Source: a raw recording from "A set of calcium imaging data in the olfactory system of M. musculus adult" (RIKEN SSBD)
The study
Two-photon GCaMP imaging in living adult mice, at several stages of the olfactory system, compares activity during nasal airflow and during odors at several dilutions. This is one trial of a concentration series that also includes blank, amyl acetate 1:300 and ethyl hexanoate trials.

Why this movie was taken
It is the amyl acetate 1:100 trial (odor and dilution inferred from the file label). The mouse is tracheotomized, with artificial sniffing at one cycle per 0.6 s (inferred). GCaMP3 (brighter when calcium rises) is in mitral/tufted cells; that these are dendrites in glomeruli is inferred. Both panels show the same 473 x 24 µm strip, 0.66 µm per pixel. Top: fluorescence in gray, lightly smoothed. Bottom: dF/F against the mean of 48-53 s, 4 µm blur: black no change, red +30%, yellow +80%, white +150% or more, blue -25%, cyan -50%. There are 202 frames, 0.109 s apart, each the mean of 3 scans, covering 48.0 to 69.8 s of a 73 s recording. Stimulus times were not recorded; onset near 55 s is inferred from other sampled trials, and offset is unknown. There is no breathing trace and no motion or bleaching correction, so tissue shifts can mimic dF/F changes.

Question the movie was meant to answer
Does calcium in this strip change around the presumed odor time, and if so where, in which direction and for how long?

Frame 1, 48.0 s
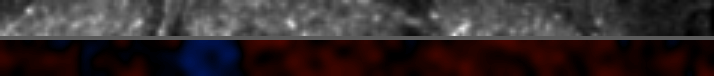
Mitral and tufted cells are the output neurons of the olfactory bulb. Each normally sends one apical dendrite into a single glomerulus, where the dendrite branches into a tuft and receives glutamate from sensory axons that share one odorant receptor. Periglomerular and other local interneurons inhibit both the axon terminals and the tufts, so an odor can raise calcium in some glomeruli and lower it in others. In other work, many sensory neurons also respond to airflow pressure, so artificial sniffing alone can drive this circuit rhythmically. The trial asks what amyl acetate adds to that drive.

Here GCaMP3 fills finely mottled neuropil, probably packed dendritic tufts, broken by darker gaps that may be glomerular borders or blood vessels. The system is at baseline, about 7 s before the presumed odor. Calcium signal across most of the strip sits slightly above its own 48-53 s average, while one patch roughly 40 µm wide, beside a dark gap, sits below it. That patch is about the size of part of a glomerulus, so its tufts may be in a trough of sniff-driven or spontaneous activity, although a slight tissue shift could also produce it. One frame cannot separate these; recurrence near every 0.6 s would favor sniff coupling.

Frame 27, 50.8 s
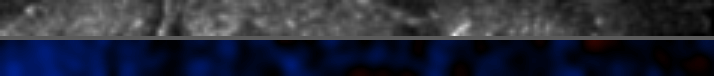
The mitral/tufted tufts are already cycling with the sniff, with no lasting rise or fall yet, as expected if the odor has not arrived. GCaMP3 dips across nearly the whole strip at 48.4, 49.0, 49.6, 50.2 and 50.8 s and swings 5-10% above those lows in between, most strongly in the neuropil at the left end. That spacing is the 0.6 s airflow cycle itself, so pressure-sensitive sensory axons are probably delivering a small volley with each sniff.

The regions do not peak together: tufts beyond the right gap lead the left end by slightly less than 0.1 s, and the patch beside the left dark gap trails it by about as much. Different sensory inputs, each with its own preferred sniff phase, would do this. Slight axial movement with pulse or breathing could add to the rhythm, although rigid movement alone would not easily produce graded delays.

The patch also drifts more slowly, about 10% low near 48.4 and 50.3 s but close to its average around 49.5-50.0 s. Its low state is therefore not a simple sniff trough and may reflect slower changes in its tufts' firing.

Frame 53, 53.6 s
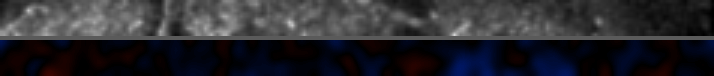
The tufts of one glomerulus, probably, fire a short run of sniff-spaced bursts before the presumed odor. Calcium rises about 15% across a patch roughly 40 µm wide beside the left dark gap, peaking at 51.1 s, with a sharp edge and little change in its neighbors. It falls back by 51.4 s, then returns at about 9% at 51.7 s and again at 52.3 s before it is gone by 52.7 s. The spacing of 0.6 s suggests that airflow briefly recruited these tufts on three successive sniffs. The mottled neuropil brightens in place, so a tissue shift is less likely. In other work, sister mitral/tufted cells synchronize through gap junctions and glutamate spillover, which could explain a patch rising together.

The other tufts keep their shallow sniff cycle, up at 51.0, 51.7 and 52.2 s and down at 52.7 and 53.2 s. Those beyond the right gap begin to sink slightly, reaching about 7% low in the later troughs. Only a weak rise of about 3% appears in the patch at the next cycles, so its stronger recruitment looks intermittent. If this is the patch noted earlier, its lows may partly reflect a reference average raised by these bursts.

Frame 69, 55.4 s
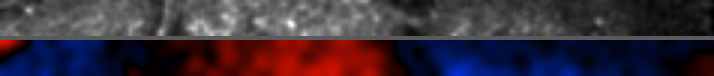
Mitral/tufted tufts in what is probably one glomerulus switch on between 55.2 and 55.4 s, close to the presumed odor onset. Calcium rises about 20% across about 90 µm of neuropil, ending sharply at the right dark gap, and more weakly toward the left gap. Its earlier sniff pulses in this interval reached only about 5%, so this is a new level of drive. The mottled texture brightens in place, so a sideways shift is unlikely. Amyl acetate may have reached this glomerulus's sensory axons, releasing glutamate onto its tufts, but a single burst needs to persist or recur before it counts as a response.

The patch beside the left gap, which burst before, rises briefly to about 10% at 54.7 s and is gone by 55.0 s, so its activity seems independent of this larger neighbor.

Tufts at the left end pulsed at 53.5, 54.1 and 54.6 s but miss the pulse due near 55.2 s and stay 5-11% low as the glomerulus switches on. Interneuron inhibition or a lost sniff of sensory input could do this. Tufts beyond the right gap had been drifting low already and now sit about 8% down.

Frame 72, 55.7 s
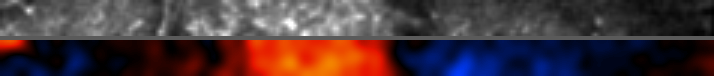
Calcium in the active glomerulus's mitral/tufted tufts steps up a second time, making an odor response more likely than a single passing burst. GCaMP3 holds near 20% through 55.6 s, then roughly doubles to 40-50% within one frame, across about 95 µm of neuropil brightening in place. A second volley from the sensory axons, probably with the next sniff, could add to calcium left by the first; the two rises are about half a cycle apart, so this is an odd beat and does not yet show sniff locking.

The jump stops sharply on both sides. On the left there is no obvious dark gap, and the adjoining patch that burst earlier stays only weakly raised. This supports two separate glomeruli, with tufts driven by different receptor inputs.

Tufts beyond the right gap now lose their own sniff pulses: they stay about 9-10% low when an upswing was due, and one slanted process there sinks to about 20% low, below its earlier troughs of 10-16%. Part of their low state began before the odor, but this step is new. Inhibition recruited by the odor, or withdrawn airflow drive, could explain it. The left end drifts back toward baseline.

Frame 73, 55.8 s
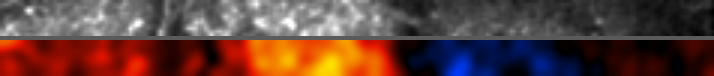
Calcium now rises in a second group of mitral/tufted tufts, about one frame after the first glomerulus's second step. Left of the left gap, GCaMP3 climbs from near baseline to roughly 15-30% across about 100 µm of neuropil; only the extreme left edge was already raised. Sensory axons to these tufts may respond to the same sniff with a slightly longer latency or weaker drive. The mottled texture brightens in place, and the jump already exceeds the roughly 8% pulses these tufts made before, so it is more than the usual sniff rhythm. Tufts at the far right also rise, by about 5%. Persistence would favor odor.

The first glomerulus keeps climbing, to about 50-75%, within the same sharp borders, so its input is probably still arriving or GCaMP3 is still catching up with the calcium. The patch between it and the left gap changes little.

Tufts just beyond the right gap stay about 8-10% low, the slanted process about 20% low, while both neighboring ends rise. A uniform brightness change cannot explain that; inhibition or missing excitation could.

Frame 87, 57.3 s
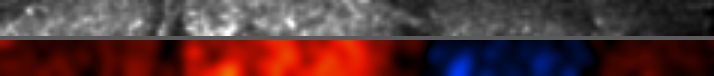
Sniffing now paces the strong mitral/tufted response, making odor-evoked input more likely than one passing burst. In the first glomerulus, GCaMP3 is high at 55.8, 56.4-56.6 and 57.1 s, with a deep trough at 56.8 s and another fall, to about 30%, at 57.3 s. That spacing fits the 0.6 s airflow cycle: sensory axons probably release glutamate with each sniff, and calcium only partly clears in between.

Tufts left of the left gap peak at about 50% at 56.0 s, then 35-40% at 56.6 s and about 25% at 57.1 s. Receptor adaptation or growing interneuron inhibition could weaken them. The far right is recruited too: its pulses of 10-14% ride on a level that stays above baseline between sniffs, so this is not just the earlier rhythm. This dim region probably understates the calcium change.

The patch beside the left gap builds to about 30% and stays up at 57.3 s as both neighbors fall, suggesting later or slower recruitment.

Tufts beyond the right gap stay 5-9% low, the slanted process about 20% low, with their sniff pulses nearly flattened. The drift began before the presumed odor, but the missing pulses began with it, which fits sustained inhibition or lost drive.

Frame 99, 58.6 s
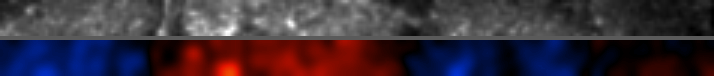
The first glomerulus's mitral/tufted tufts keep following the sniff, but each pulse now reaches a lower level. GCaMP3 peaks near 40-45% at 57.7 s, falls to about 20% at 58.0 s, recovers to about 35% at 58.2-58.4 s and drops to about 14% at 58.6 s. The odor may be clearing, receptors may be adapting, or periglomerular inhibition may be growing.

Tufts left of the left gap slide from excitation into a deficit: a last rise of roughly 8% at 57.8 s gives way to 2-6% below baseline from 58.0 s, reaching 10% low by 58.6 s. They stay below baseline as the first glomerulus rebounds, so shared movement cannot easily explain the whole pattern. Delayed interneuron inhibition or withdrawn sniff-driven input could. In other work, suppressed mitral/tufted calcium was nearly always accompanied by reduced glutamate input (PMC8059884), which would favor withdrawn input.

The patch beside the left gap stays 15-30% up, with one small spot near 30-40%, perhaps a more persistently active dendrite.

Tufts beyond the right gap are not uniformly suppressed: they approach baseline at 57.5-57.8 and 58.2 s, then sink again. Rising alongside the first glomerulus argues against fast inhibition from it, and suggests that their weak sniff input is returning.

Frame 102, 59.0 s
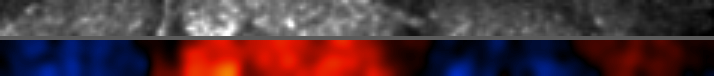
The patch of mitral/tufted tufts beside the left gap abruptly joins the sniff-paced response, one frame behind its larger neighbor. In the first glomerulus, GCaMP3 climbs from about 14% to 28% by 58.9 s, one cycle after its last peak, and is still near 26% at 59.0 s. This pulse is lower than the previous one of about 36%, so the step-by-step decline goes on: each sniff still brings sensory input, but less of it reaches these tufts, through odor clearance, receptor adaptation or inhibition.

The patch stays near 15-20% through 58.9 s, then jumps to 30-40% across its roughly 40 µm width, with its lower spot near 50%. Its neuropil brightens in place up to a sharp left edge. The delay of about 0.1 s matches the lag these tufts showed in the resting rhythm and suggests separate sensory input with longer latency, though spillover from the neighbor could contribute.

Tufts left of the left gap stay about 7-10% low through this sniff, consistent with inhibition or lost drive. Those beyond the right gap also remain about 5% low, while the far right pulses to about 8%, as it has with earlier sniffs.

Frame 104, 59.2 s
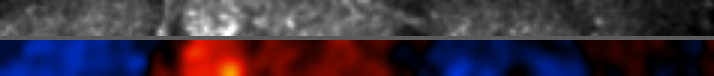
The two neighboring glomerular patches now part ways: mitral/tufted tufts in the first glomerulus end their pulse, while those beside the left gap stay active. In the first glomerulus, GCaMP3 falls from about 26% to 17% within one frame, then to roughly 11% at 59.2 s. Troughs at 58.0, 58.6 and now 59.2 s keep the 0.6 s spacing, strengthening the case for sniff-paced input.

The smaller patch holds near 30-35% and its lower spot near 50-55%, still behind a sharp left edge. Spillover from the neighbor is therefore a less likely sole driver; its own later or longer-lasting sensory input, or slower calcium clearance in its dendrites, would fit better.

Tufts left of the left gap sink from about 7% to 12% low, and the far right loses most of its pulse. These swings match the size of the sniff rhythm before the odor, so they are probably the ordinary cycle carried on a lowered or raised level. Axial movement could add to it but cannot easily explain the patch staying up. Tufts beyond the right gap remain low.

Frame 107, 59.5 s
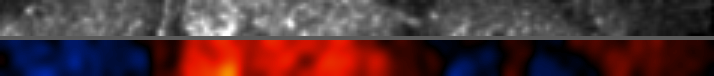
The next sniff probably drives a new volley of sensory input into the first glomerulus, so the odor-period response is still going. GCaMP3 in its mitral/tufted tufts lingers near 11% at 59.3 s, then climbs to about 20% at 59.4 s and 25% at 59.5 s, with the mottled neuropil brightening in place. The rise comes about 0.6 s after the last one and falls slightly short of it, so input recurs on schedule while its strength keeps easing.

The patch beside the left gap dips to roughly 22-24% at 59.3-59.4 s and regains about 32% by 59.5 s. The parting I described at 59.2 s was therefore partly a lag: its tufts also follow the sniff, with a later, shallower trough, perhaps because calcium clears more slowly there.

Tufts left of the left gap recover only to about 7% low, those beyond the right gap approach baseline in places, and the far right rises about 10%. This strip-wide upswing could be shared airflow drive or axial movement, but the persistent left deficit still suggests inhibition or lost input.

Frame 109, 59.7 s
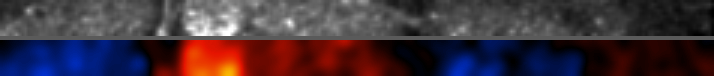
The two neighboring glomerular patches again move in opposite directions for a moment, because the smaller one peaks about 0.1 s later in the sniff. In the first glomerulus, GCaMP3 in mitral/tufted tufts falls from 25% to about 20% at 59.6 s and 13% at 59.7 s, heading for a trough about 0.6 s after the last, as sniff-paced input predicts. The patch beside the left gap climbs instead to about 41% at 59.6 s, and its lower spot to about 65%, above the previous sniff's level, and has only begun to slip by 59.7 s. Its sensory axons may be recruited later in each sniff, and on this sniff more strongly, or calcium may be summing because it clears slowly. Spillover alone should not grow as the neighbor fades. In other work, glutamate input to different glomeruli begins at latencies that differ by tens of milliseconds to over 100 ms within a sniff (PMC8059884), enough for such a lag.

Tufts left of the left gap and beyond the right gap sink again, to roughly 10% and 6% low, while the far right loses part of its rise. This is the ordinary falling phase of their sniff cycle, with axial movement possibly adding to it.

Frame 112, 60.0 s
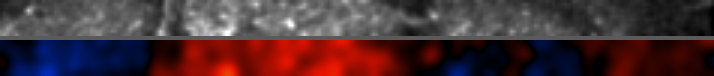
The next sniff probably re-excites the first glomerulus while calcium in the patch beside the left gap is still clearing, so the two sets of mitral/tufted tufts again run at different sniff phases. In the first glomerulus, GCaMP3 reaches a trough near 9% at 59.8 s, 0.6 s after the last one, then climbs to about 22% by 60.0 s as its mottled neuropil brightens in place. Odor-period drive therefore still recurs, a little more weakly than on the last sniff.

The patch falls from about 38% at 59.7 s to about 20%, and its lower spot from about 60% to 35%. Such a large fall shows that calcium in these dendrites can clear within a few tenths of a second, so slow clearance alone does not explain the patch's lag. Opposite changes in adjoining tufts argue against shared movement or simple spillover, and favor separate inputs at different sniff phases.

Tufts left of the left gap stay about 7-12% low, while those beyond the right gap approach baseline and the far right rises about 7%, through airflow drive or movement.

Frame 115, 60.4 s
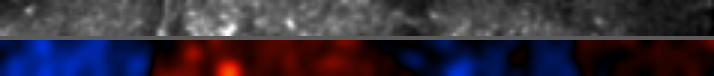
The first glomerulus completes another sniff cycle, its mitral/tufted tufts again answering slightly more weakly. GCaMP3 stays near 21% through 60.2 s, slips to about 16% at 60.3 s and reaches roughly 8% at 60.4 s, 0.6 s after the last trough. The peak of about 22% continues the gradual run-down from 28% and 25% on the two previous sniffs, so odor clearance, receptor adaptation or inhibition is probably reducing the drive.

The patch beside the left gap largely misses this sniff. Its tufts fade to about 15% when the earlier rhythm predicted a new peak, while its lower spot edges up from about 35% to 40%. Shared axonal input may have been too weak this time to recruit most tufts, with one dendrite or small cluster still firing or clearing calcium slowly.

Tufts left of the left gap sink to about 13% low, and those beyond the right gap also fall. Withdrawn airflow drive, inhibition or axial movement could contribute, but movement would not easily spare the spot.

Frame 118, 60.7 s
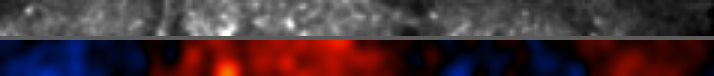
The next sniff probably brings another volley of sensory input to the first glomerulus, so the odor-period drive continues. GCaMP3 in its mitral/tufted tufts stays near 8% at 60.5 s, then climbs to about 15% at 60.6 s and 19% at 60.7 s, with the mottled neuropil brightening in place. The rise is again about 0.6 s after the previous one and slightly below it, so the drive is fading step by step and has not shut off.

The patch beside the left gap recovers only slightly, to 15-20%, lagging its neighbor as before. Its lower spot holds near 40% through the trough and reaches about 45%, perhaps a dendrite with sustained firing or slow calcium clearance rather than sniff-locked input.

Tufts left of the left gap ease from about 13% to 6% low, those beyond the right gap approach baseline in places, and the far right reaches about 10% at 60.7 s. Shared airflow drive or axial movement could lift all three, but the remaining left deficit still fits inhibition or lost input.

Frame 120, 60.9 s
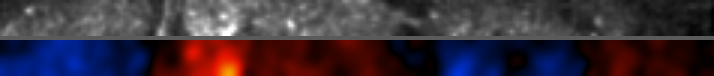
The patch of mitral/tufted tufts beside the left gap rejoins the sniff rhythm as the first glomerulus ends its pulse. GCaMP3 in the patch climbs from 15-20% to about 25-30% at 60.8 s and stays there at 60.9 s, while its lower spot rises from about 45% to 55%. This comes 1.2 s, or two cycles, after its 59.6 s peak, so the tufts probably skipped one sniff. My suggestion that their shared input had become too weak now looks premature; intermittent recruitment near threshold fits better.

In the first glomerulus, calcium falls from about 19% to 14% and then 8%, heading for a trough at the expected phase. The opposite changes meet at a sharp border, again favoring separate, later sensory input to the patch over spillover or shared movement.

Tufts left of the left gap and beyond the right gap sink to roughly 10% and 7% low, and the far right weakens. Fading airflow drive, inhibition or axial movement could contribute.

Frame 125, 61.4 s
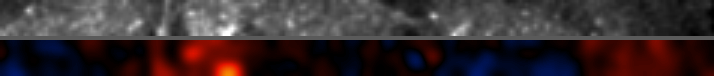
The first glomerulus's mitral/tufted tufts almost fail to answer this sniff, so their odor-period drive is probably ending. GCaMP3 shows only a small rise to about 8% at 61.1 s, where the rhythm predicted a pulse, then falls to about baseline by 61.4 s. Odor clearance, receptor adaptation or inhibition could do this; one nearly missed pulse cannot separate them, but it completes a steady decline over many sniffs.

Suppressed tufts are released at the same moment. Those left of the left gap recover from about 11% low to slightly above baseline by 61.2-61.3 s, their first full recovery since 58.0 s, then slip back to baseline at 61.4-61.5 s. Those beyond the right gap rise above baseline at 61.1-61.2 s, where a slanted process, probably a dendrite, swings from about 18% low to 11% above. The far right gives its largest recent pulse, about 14%. Excitation ending in one place while deficits lift in others points to a common cause, probably the odor leaving, with inhibition easing or airflow drive returning. An axial shift could contribute to the slanted process.

The patch beside the left gap stays about 20% up and its lower spot near 50%, so its calcium outlasts its neighbor's.

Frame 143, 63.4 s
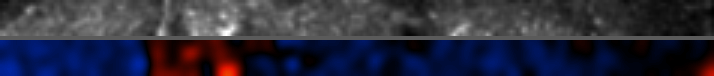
The odor-period response has probably ended in the first glomerulus, while the patch beside the left gap keeps firing. GCaMP3 in the first glomerulus's mitral/tufted tufts sinks about 5% below baseline by 61.9 s and stays there. Its tufts also lose the small sniff pulse they had before the odor, although their left neighbors keep theirs. Lost airflow drive or lingering inhibition would silence them in this way; calcium extrusion below the resting average or bleaching could add to the low level but not remove a rhythm. This also shows that movement of the whole strip cannot be what makes the rhythm.

The patch instead builds from about 20% to 34% at 61.9 s, its lower spot near 60%, just as its neighbor dips. It pulses again at 62.4 and 63.1 s, to 25-28%, and reaches about 10% at 63.4 s, the spot near 30%. Its sensory input therefore outlasts its neighbor's but may now be weakening.

Tufts left of the left gap alternate between near baseline and about 9% low, with lows near 62.2, 62.8 and 63.3 s, so they are back on their sniff cycle at a slightly lowered level. Slanted processes beyond the right gap follow the same cycle about 0.1 s earlier, the lead seen before the odor.

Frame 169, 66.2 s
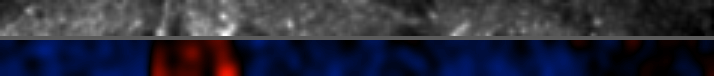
Calcium in the patch beside the left gap is slowly running down while still following the sniff, so its mitral/tufted tufts are probably losing their drive. GCaMP3 rebounds to about 15% at 63.7-63.8 s, so the low at 63.4 s was partly a trough. At successive pulses, however, its lower spot declines from roughly 40% at 63.8 s to 30% at 64.4-65.0 s and 25% at 65.7-66.2 s, and the patch as a whole from 16% to 9%. Odor clearance, adaptation or inhibition could cause this.

The first glomerulus stays between baseline and 7% low, supporting the end of its response near 61.4 s. A faint sniff rhythm of a few percent returns, as if airflow were beginning to drive its tufts again.

Tufts left of the left gap keep pulsing with each sniff, but their peaks slip from about 7% at 63.7 s to baseline near 65.0 s and just below it at 66.0 s, with troughs of 7-10%. They are on the falling phase at 66.2 s. Slower drift in excitability or tonic inhibition could lower them, and with no odor-period counterpart bleaching or focus could contribute. Slanted processes beyond the right gap still lead this cycle by about 0.1 s.

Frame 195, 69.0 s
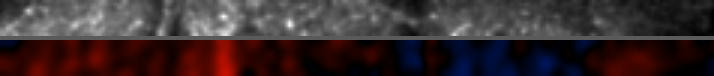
The patch beside the left gap keeps receiving drive of variable strength, so its mitral/tufted tufts have not simply run down. GCaMP3 across them jumps from about 4% to 24% at 66.7 s, pulses again to about 20% at 67.3 s and 15% at 67.9 s, and returns to 24% at 68.6 s, the lower spot near 35-40% at the two largest peaks. All of these fall on the 0.6 s cycle, with only the size changing. Variable recruitment by airflow, lingering odor or spontaneous input could all produce this, and the patch burst in the same intermittent way before the odor.

Tufts left of the left gap also keep to the sniff, with peaks rising from about 2% at 66.7 s to 4%, 6% and 7-9% by 69.0 s and troughs easing from 8% to 3% low. Their rhythm is therefore unchanged while the level beneath it climbs slowly, as a lifting of inhibition or a slow gain in excitability might do. The far right rises at similar times, so shared airflow drive or axial movement may contribute.

The first glomerulus stays near or slightly below baseline, its sniff pulses reaching about 3% at 69.0 s, as before the odor; this is too small to count as a renewed response.

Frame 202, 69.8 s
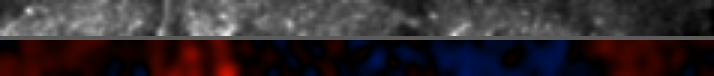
The mitral/tufted tufts left of the left gap are cycling around a level near or above baseline, so their earlier deficit has gone. GCaMP3 there falls from about 7% up at 69.0 s to 5% below baseline at 69.4 s and peaks near 10% at 69.7 s before dropping again. One sniff separates the two highs, so airflow probably paces them. The slanted processes beyond the right gap turn up about 0.1-0.2 s before the left end does, keeping the lead they had throughout.

The patch beside the left gap stays about 10% up, and its lower spot near 20%, with little dip as its neighbors fall. Its tufts therefore probably still receive separate input or clear calcium slowly.

The first glomerulus only flickers a few percent around baseline, so its weak rise at 69.0 s was no renewed response. Over the trial, its sniff-paced excitation from 55.3 to about 61 s remains the clearest candidate odor response, joined by the brief rise then deficit left of the left gap and the pulses at the far right over the same window. Without stimulus times, the link to amyl acetate stays inferred.

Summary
Mitral/tufted cells receive glutamate in glomeruli from sensory axons that usually share one odorant receptor, while local interneurons inhibit both. Because many sensory neurons also sense airflow, sniffing alone can drive this circuit, and GCaMP3 cycles by 5-10% every 0.6 s across the strip before the presumed odor. The patch beside the left gap burst on three sniffs from 51.1 s. From 55.3 s, a probable glomerulus about 95 µm wide switched on, reaching 50-75% at 55.8 s and peaking again at 56.5 s. Its sniff-paced pulses then declined steadily, with troughs at 58.0, 58.6, 59.2, 59.8 and 60.4 s. It returned to baseline by 61.4 s, then sat about 5% below and lost its resting rhythm for about 2 s. Tufts left of the left gap rose at 55.8-57.8 s, slid to 10-13% low between 58.6 and 61.0 s, recovered abruptly at 61.2 s and ended near or above baseline. The far right pulsed 5-15% above baseline from 55.8 to about 61.5 s. The smaller patch strengthened later, outlasted its neighbor and was still about 10% up at 69.8 s. Tufts beyond the right gap drifted low before the odor, dropped further and lost their pulses at 55.4-57 s, and recovered at 61.1 s.

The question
Largely answered for timing. Calcium rises near the presumed onset in the first glomerulus for about 6 s (55.3 to about 61 s); 55.8 s shows it best, and 59.5 s its continued pulsing. Left of the left gap, tufts rise for about 2 s, then fall below baseline (59.5, 60.9 s). The far right rises weakly over the same 6 s. Lows beyond the right gap began before 55 s, but deepened with the odor. These changes end together near 61.0-61.5 s, probably at odor offset, and are absent from a blank trial. At amyl acetate 1:300 the left tufts again rise then fall, and the first glomerulus responds more weakly. The patch beside the gap is less secure: it burst before the odor and also rises, by about 14%, in the blank. Without stimulus times, an odor cause is likely but not proven, and true inhibition is not established.

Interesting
1. Adjoining tufts follow different sniff phases: the smaller patch peaks about 0.1 s after the first glomerulus (59.6 against 59.5 s), and did so before the odor too. They may receive different receptor inputs with different latencies. Fairly sure of the lag, because it recurs throughout and in the blank. Image faster with an airflow trace, and map receptor identity.

2. Tufts left of the left gap go from excitation to a deficit from 58.0 s while the first glomerulus still pulses, and are released at 61.2 s as it stops. Delayed interneuron inhibition or reduced sensory release could do this; in other work suppressed mitral/tufted calcium nearly always came with reduced glutamate input (PMC8059884). The switch is clear, the cause uncertain. Image glutamate at these tufts alongside calcium, and block GABA receptors locally.

3. The smaller patch's lower spot stays near 40-45% at 60.4-60.7 s while surrounding tufts fade to about 15%. One dendrite, or a small cluster, may fire longer or clear calcium slowly. Low confidence, since the spot could hold processes of another cell. Label single cells sparsely, and record their spikes during imaging.

